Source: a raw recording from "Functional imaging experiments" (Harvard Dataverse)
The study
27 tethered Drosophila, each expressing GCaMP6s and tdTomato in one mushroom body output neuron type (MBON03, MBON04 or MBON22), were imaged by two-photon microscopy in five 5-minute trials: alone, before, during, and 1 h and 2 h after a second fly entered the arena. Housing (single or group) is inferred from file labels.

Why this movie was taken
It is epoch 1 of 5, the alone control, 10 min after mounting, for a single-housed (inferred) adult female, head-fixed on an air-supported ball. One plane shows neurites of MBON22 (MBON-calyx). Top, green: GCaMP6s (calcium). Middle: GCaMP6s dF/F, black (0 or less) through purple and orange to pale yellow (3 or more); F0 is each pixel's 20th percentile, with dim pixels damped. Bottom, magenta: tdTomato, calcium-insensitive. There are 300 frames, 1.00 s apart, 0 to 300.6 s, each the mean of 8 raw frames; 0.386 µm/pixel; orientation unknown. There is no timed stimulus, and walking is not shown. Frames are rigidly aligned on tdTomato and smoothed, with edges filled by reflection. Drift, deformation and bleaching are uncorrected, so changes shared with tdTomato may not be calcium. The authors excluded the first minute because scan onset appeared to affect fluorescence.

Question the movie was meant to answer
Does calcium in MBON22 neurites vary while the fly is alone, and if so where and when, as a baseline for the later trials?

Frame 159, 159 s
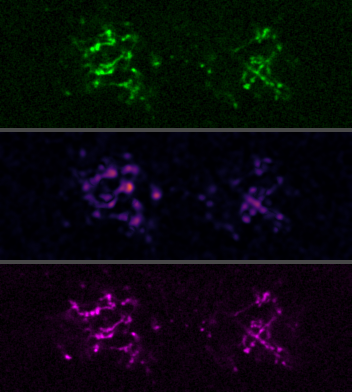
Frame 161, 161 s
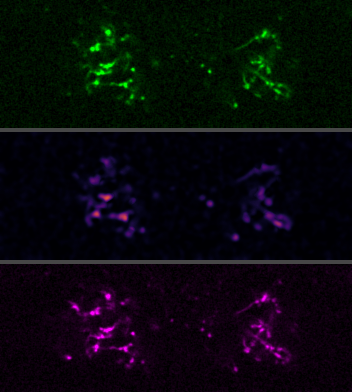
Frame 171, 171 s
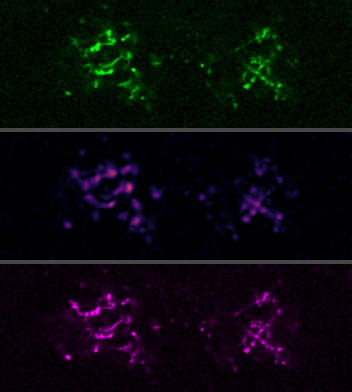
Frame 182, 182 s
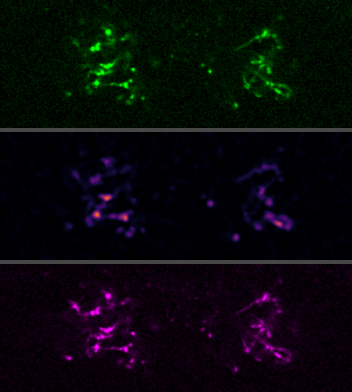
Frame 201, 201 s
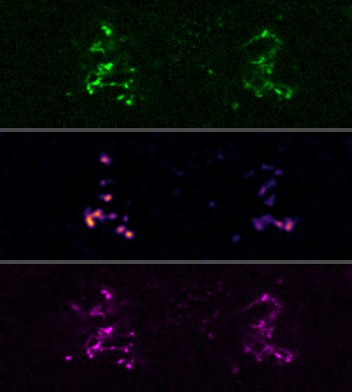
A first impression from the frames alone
Outer neurites poor in GCaMP6s show slow calcium rises in step across both hemispheres, far larger than in the main branches. Seen: the outer spot is almost absent in dF/F at 163 s and distinct at 171 s, while its tdTomato stays clear. My notes record a two- to threefold GCaMP6s rise from 165 to 170 s, a plateau past 180 s and a decline by 196 s. The outer tip and the opposite outer branch end change with it, while the main branches change by about 5%. The signal climbs through focus wobbles and survives the 178 s depth shift. Established: GCaMP6s is much faster than a plateau of over 10 s, so calcium entry was probably sustained or repeated. Inference: these neurites are either a compartment of MBON22 with low resting calcium and separate input, or a second labelled cell pair carrying a bilateral state signal. In the second case, whole-field averages would mix two cell types.

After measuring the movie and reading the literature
A second, independent bilateral signal in "MBON22" recordings
In one fly, in all five recordings of a brain cell type linked to memory, the outer branches carried their own slow calcium signal, shared between left and right but mostly not with the main branches, which suggests that a second cell type or an independent part of the same cell is being recorded.

What cannot be settled comes first. The cell behind these outer neurites is unidentified: there is no z-stack, single-cell label or driver information, and walking is not shown. All results come from one fly, five movies.

MBON22 (MBON-calyx) is a single neuron per hemisphere, and this recording was its calcium baseline while the fly was alone. The first reader saw outer neurites, poor in GCaMP6s, brighten together on both sides while the main branches did not. The pixels confirm this. At nearly the same plane, GCaMP6s rose 1.75- to 2.6-fold in 4 of 4 outer regions, including one in the other hemisphere, while tdTomato changed by 0-14%. Six main or midline regions followed tdTomato and two empty patches stayed dark. The signal then decayed slowly, rather than holding a clear plateau.

It is one of many events. Across the five movies the left outer signal had 42 peaks or troughs; 40 were matched on the right within 2 s, but only 15 in the main arbor, against 11.1 by chance. Left-right correlation was 0.57 in this movie and 0.86-0.96 in the four later epochs, where more of this material is in plane. It holds whichever plane correction is used, or none.

Independence from the main arbor is less clean. After plane correction their correlation within a hemisphere is -0.25 to 0.39, but without it 0.76 to -0.70, so focus shifts matter. Both populations are nonetheless measured reliably, and thirds of the main arbor agree with each other (0.44-0.88).

The green-to-red ratio is bimodal in epochs 2-5 and mirror-symmetric, and thick stems share the outer signal. I favour a second labelled cell type (about 68%, inference) over a compartment of MBON22 (about 25%). Against the former, the ratio rises gradually along the left stem before jumping. Two MBON22 homologues should mirror each other and so explain the layout poorly.

The nearest paper opened, PMC4273437, gives MBON22 bilateral terminals in the crepine. Bilateral synchrony may therefore need only a bilateral axon, not a brain-state signal. What remains new is the pair of weakly coupled signals in one recording. Off-target expression in split-GAL4 lines is a known caution.

Averaging of eight raw frames and rigid alignment could blur neighbouring neurites, and focus shifts distort raw green, but neither readily gives synchrony between outer neurites on opposite sides that the main branches between them largely lack. Whole-field averages would mix two sources: the outer set holds 3-19% of green and 11-44% of red. The record does not mention this; the paper was not found.

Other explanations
(a) Separate compartment of MBON22, about 25%. For: compartmentalised activity occurs in a mushroom body neuron, APL (PMC7541083); low resting calcium could lower G/R; the gradual stem ratio; residual coupling to the main arbor. Against: thick stems share the lateral signal, and the weak coupling would have to recur in both hemispheres in 5 of 5 movies.
(b) Left MBON22 versus right MBON22, about 3%. Against: mirror-image homologues should not leave one owning the lateral and the other the medial territory on both sides (inference).
(c) Focus, motion or averaging, about 3%. For: without plane regression the outer and main signals correlate at 0.76 in this movie and -0.45 to -0.70 in epochs 3-5, so plane shifts strongly affect raw green. Against: left-right r is 0.45-0.50 in this movie and 0.83-0.97 in the others with 0, 3, 10 or 20 plane components, and when the plane model uses main-arbor pixels only; matched planes and empty patches.
(d) Bleed-through, laser drift, clipping or vignetting, about 1%. Against: main branches would share it. Scan onset raises the outer ratio over the first ~15 s in every epoch; event counts use frames 60-290.

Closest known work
Nearest: PMC4273437 (opened, passages read): MBON-calyx/MB-CP1, one cell per hemisphere, dendrites in calyx, pedunculus and lateral horn, terminals bilaterally in the crepine. Same: anatomy that predicts bilateral synchrony. Left as new: two weakly coupled, mirror-symmetric signals in a recording labelled MBON22, in one fly.
PMC4273436 (opened, passages read): off-target expression in split-GAL4 lines is cautioned. Same: the caveat. Differs: no imaging of this confound in the passages read.
PMC7541083 (opened, passages read): compartmentalised APL activity under local stimulation. Differs: another neuron, evoked.
PMC10168698 (opened, passages read): walk-correlated brain-wide components, some mirrored left and right. Differs: not MBON22 neurites.
PMC7909955 (opened, passages read): connectome listing MBON22; no activity.
PMC7582864 (opened, passages read): social experience raises gamma Kenyon cell activity, calyx region included; another cell type.
PMC10945696 (opened): no match for calyx or MBON22.

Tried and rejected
Measurements against the reading: raw G/R left-right r was about 0 in epoch 1 (20 noisy right-hand pixels) and 0.35 in epoch 2; the plane-regressed green versions gave 0.44-0.57 and 0.90-0.95. Un-regressed outer-main correlation was 0.76 in epoch 1 and -0.07, -0.45, -0.61, -0.70 in epochs 2-5, so the weak coupling depends on removing plane shifts. The outer signal keeps r 0.21 with the left main arbor in epoch 1 and 0.39 in epoch 3. A right outer dot (297,60) and (288,82) did not follow the spot (-0.09, 0.05). Un-regressed tdTomato is itself correlated left-right (0.72-0.97). 2 of 42 counted events had no right-hand match, both in the main movie. My first report called the ratio step sharp without measuring it; once measured, the left stem shows a gradual rise before the jump, so that claim is withdrawn. Plateau: weakened to a slow decay. The reader's bilateral state signal is untested.

